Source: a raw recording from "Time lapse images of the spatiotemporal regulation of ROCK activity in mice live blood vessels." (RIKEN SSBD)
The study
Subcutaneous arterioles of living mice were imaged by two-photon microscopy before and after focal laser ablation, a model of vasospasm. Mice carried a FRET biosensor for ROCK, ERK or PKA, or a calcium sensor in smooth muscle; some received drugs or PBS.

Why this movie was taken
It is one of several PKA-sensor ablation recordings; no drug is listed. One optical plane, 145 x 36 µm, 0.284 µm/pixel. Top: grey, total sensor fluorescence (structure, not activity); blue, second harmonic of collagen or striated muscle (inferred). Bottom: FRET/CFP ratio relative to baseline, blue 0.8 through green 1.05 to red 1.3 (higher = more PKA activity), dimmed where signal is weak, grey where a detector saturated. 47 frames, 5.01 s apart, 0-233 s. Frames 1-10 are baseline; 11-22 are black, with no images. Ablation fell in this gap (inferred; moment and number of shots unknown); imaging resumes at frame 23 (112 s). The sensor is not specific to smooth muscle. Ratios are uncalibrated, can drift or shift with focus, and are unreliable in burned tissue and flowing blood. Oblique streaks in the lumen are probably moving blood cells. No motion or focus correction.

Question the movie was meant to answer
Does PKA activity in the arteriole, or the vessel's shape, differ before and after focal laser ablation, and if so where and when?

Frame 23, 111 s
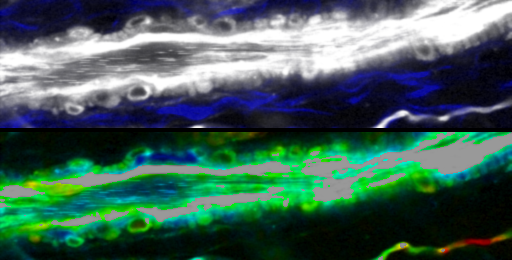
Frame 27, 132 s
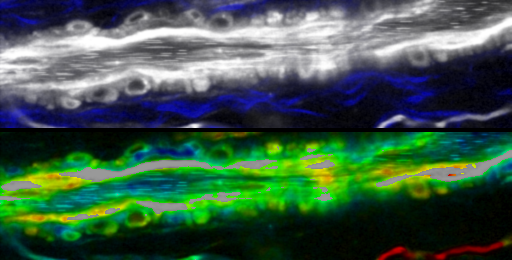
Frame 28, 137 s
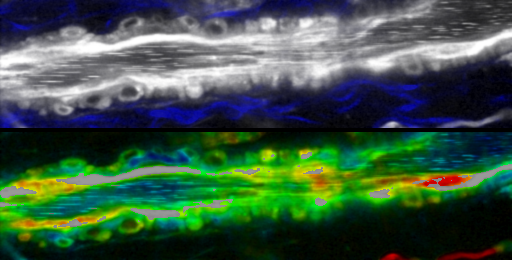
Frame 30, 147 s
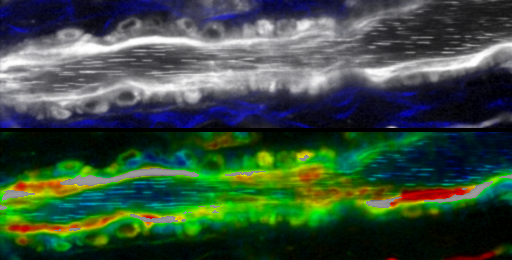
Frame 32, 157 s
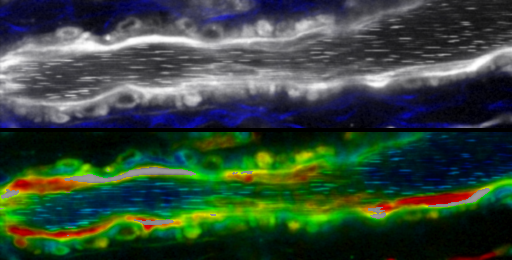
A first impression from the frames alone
Newly imaged part of the outer thin structure reads lower than its already imaged part, then climbs to match: possible scan-induced ratio rise. Seen: at baseline only part of this structure lies in the field, and it climbs from mid-scale to the top within about 10-15 s. When constriction pulls more of it into view (111-116 s), the newly visible bent part reads lower than the part imaged throughout. By 122-132 s the visible parts read near the top. Inference: the ratio may rise with local laser exposure, through bleaching or a light-evoked cAMP/PKA response, rather than with vessel injury. This is an accidental fresh-versus-exposed comparison inside one structure. Its identity (nerve, capillary or fibroblast process) is unknown. The crest of the bend touched the field edge at baseline, so exposure was not strictly zero.

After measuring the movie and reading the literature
Fibre's "activity" rise may come from imaging
In one movie, most stretches of one thin fibre beside a vessel read low on an enzyme-activity sensor when first scanned and climbed over the next few scans, both before and after the injury, so the rise may come from imaging rather than injury, although one spot at the edge of the picture was scanned repeatedly and did not rise.

The decisive tests cannot be run here: raw channels, laser powers and a dead sensor are missing. One test that could be run went against a simple scan-dose account. The tip of the fibre's bend sat in the field for about six baseline scans and stayed at 1.03-1.09, although the field edge itself does not lower the ratio.

Beside the arteriole runs one thin, bright fibre of unknown identity. Before injury, its visible stretch climbed from 1.13 to 1.29 in four scans, in 26 of 26 columns, while dimming in all 26. After the gap the tissue had moved about 13 rows upward, bringing new fibre into view. In that image the new limb and dip read 1.07-1.09 and the previously scanned stretch 1.29. At similar grey level the newly seen fibre averaged 1.10, close to the 1.125 of the first stretch at its own first scan. Within two scans 46 of 47 newly seen columns rose. The observation is confirmed, but matching is untestable above the 1.30 ceiling.

The rise therefore need not reflect injury; scanning is the likelier driver (about 0.65). Elapsed time and scan number are not separable after the gap, and all evidence is from one fibre. Saturation alone fails, because the unsaturated dip reads low.

The mechanism is untested. Splitting total light into two channels, both fall in four of five stretch means, CFP faster, which suits bleaching; the dip does the opposite. By column only 20 of 44 show both falling, and 1-2 of 44 show the pattern of a pure kinase response. Focus changes spoil much of this test. Tissue of equal brightness rose only 0 to 0.02 at baseline, against 0.15 in the fibre, so the fibre is special: fragile fluorophores, autofluorescence or a real light response. The dip slipped back to 1.24 by frame 27, and the right tip stayed low at fixed columns.

Processing matters. The movie is an 8-bit ratio, smoothed, clipped at both ends, without motion correction; hue inversion assumes a linear scale; aborted scans were dropped, so exposure in the gap is unknown. These could distort amplitudes and hide a plateau. They do not easily create a low-to-high climb in newly seen, unsaturated pixels beside a stable stretch.

None of three other movies repeats it; one dim fibre stayed flat at the colour floor. The paper was not found. The nearest opened work, PMC3072413, already shows light-driven CFP/YFP imbalance. What remains is a caution: this fibre's rise should not be read as injury-evoked PKA activity without controls.

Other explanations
1) Light-evoked cAMP/PKA rise in this fibre (about 0.15). For: confined to the fibre; neighbours of equal brightness spared. Against: CFP-down with FRET-up in only 1-2 of 44 columns, a weak test because focus changed.
2) Injury-evoked PKA activation (about 0.1). Against: the same rise occurred in frames 1-4 before the gap. For: the new parts were seen only after injury, so a delayed or added component in them is not excluded, and the edge crest rose only afterwards.
3) Fixed differences along the fibre plus focus or background mixing (about 0.15). For: right tip stays low at fixed columns, crest tip never rose at baseline, dip brightened as it rose. Against: 46 of 47 newly seen columns rose.
4) Saturation or display clipping alone (about 0.05). Against: the dip has no saturated pixels and reads 1.07; fibre pixels rise 0.149-0.169 across grey levels 60-220. It does affect crest and bead, and hides anything above 1.30.
5) Autofluorescence whose bluer part fades faster: part of the photophysical 0.5, not separable here.

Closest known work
Nearest: PMC3072413 (opened at search words). Same: CFP and YFP differ in photostability and light alone shifts CFP brightness. Differs: cultured cells, one-photon, deliberate YFP-wavelength illumination. Left as new: only an accidental fresh-versus-scanned comparison along one fibre in a living mouse.
PMC5038762 (opened): lists fast YFP bleaching, photoconversion and phototoxicity; YFP loss would lower the ratio, opposite to here.
PMC4196583 (opened): intravital vessel FRET protocol warning about excessive bleaching and baseline changes; no such comparison in the passages read.
PMC3084777 (opened): mTurquoise bleaches less than CFP.
PMC7383902 (opened): PKA/ERK FRET mice under two-photon; no bleaching passage returned.

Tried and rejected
- Saturation as the whole cause: rejected.
- Field-edge processing lowering the ratio, as an excuse for the crest: rejected; edge-row fibre reads 1.30.
- A movie-wide rise: rejected; median baseline change 0.003.
- My first wording that estimated FRET and CFP fall 'in most stretches': true of 4 of 5 stretch means, but only 20 of 44 columns; probability lowered.
- My first wording that 'each stretch' rises: withdrawn for the edge crest and right tip.
- Lumen blood as an always-fresh control: unusable, wall signal mixed in.
- Lower-left wall strip, 1.03 to 1.14-1.16 before ablation: noted, not pursued.

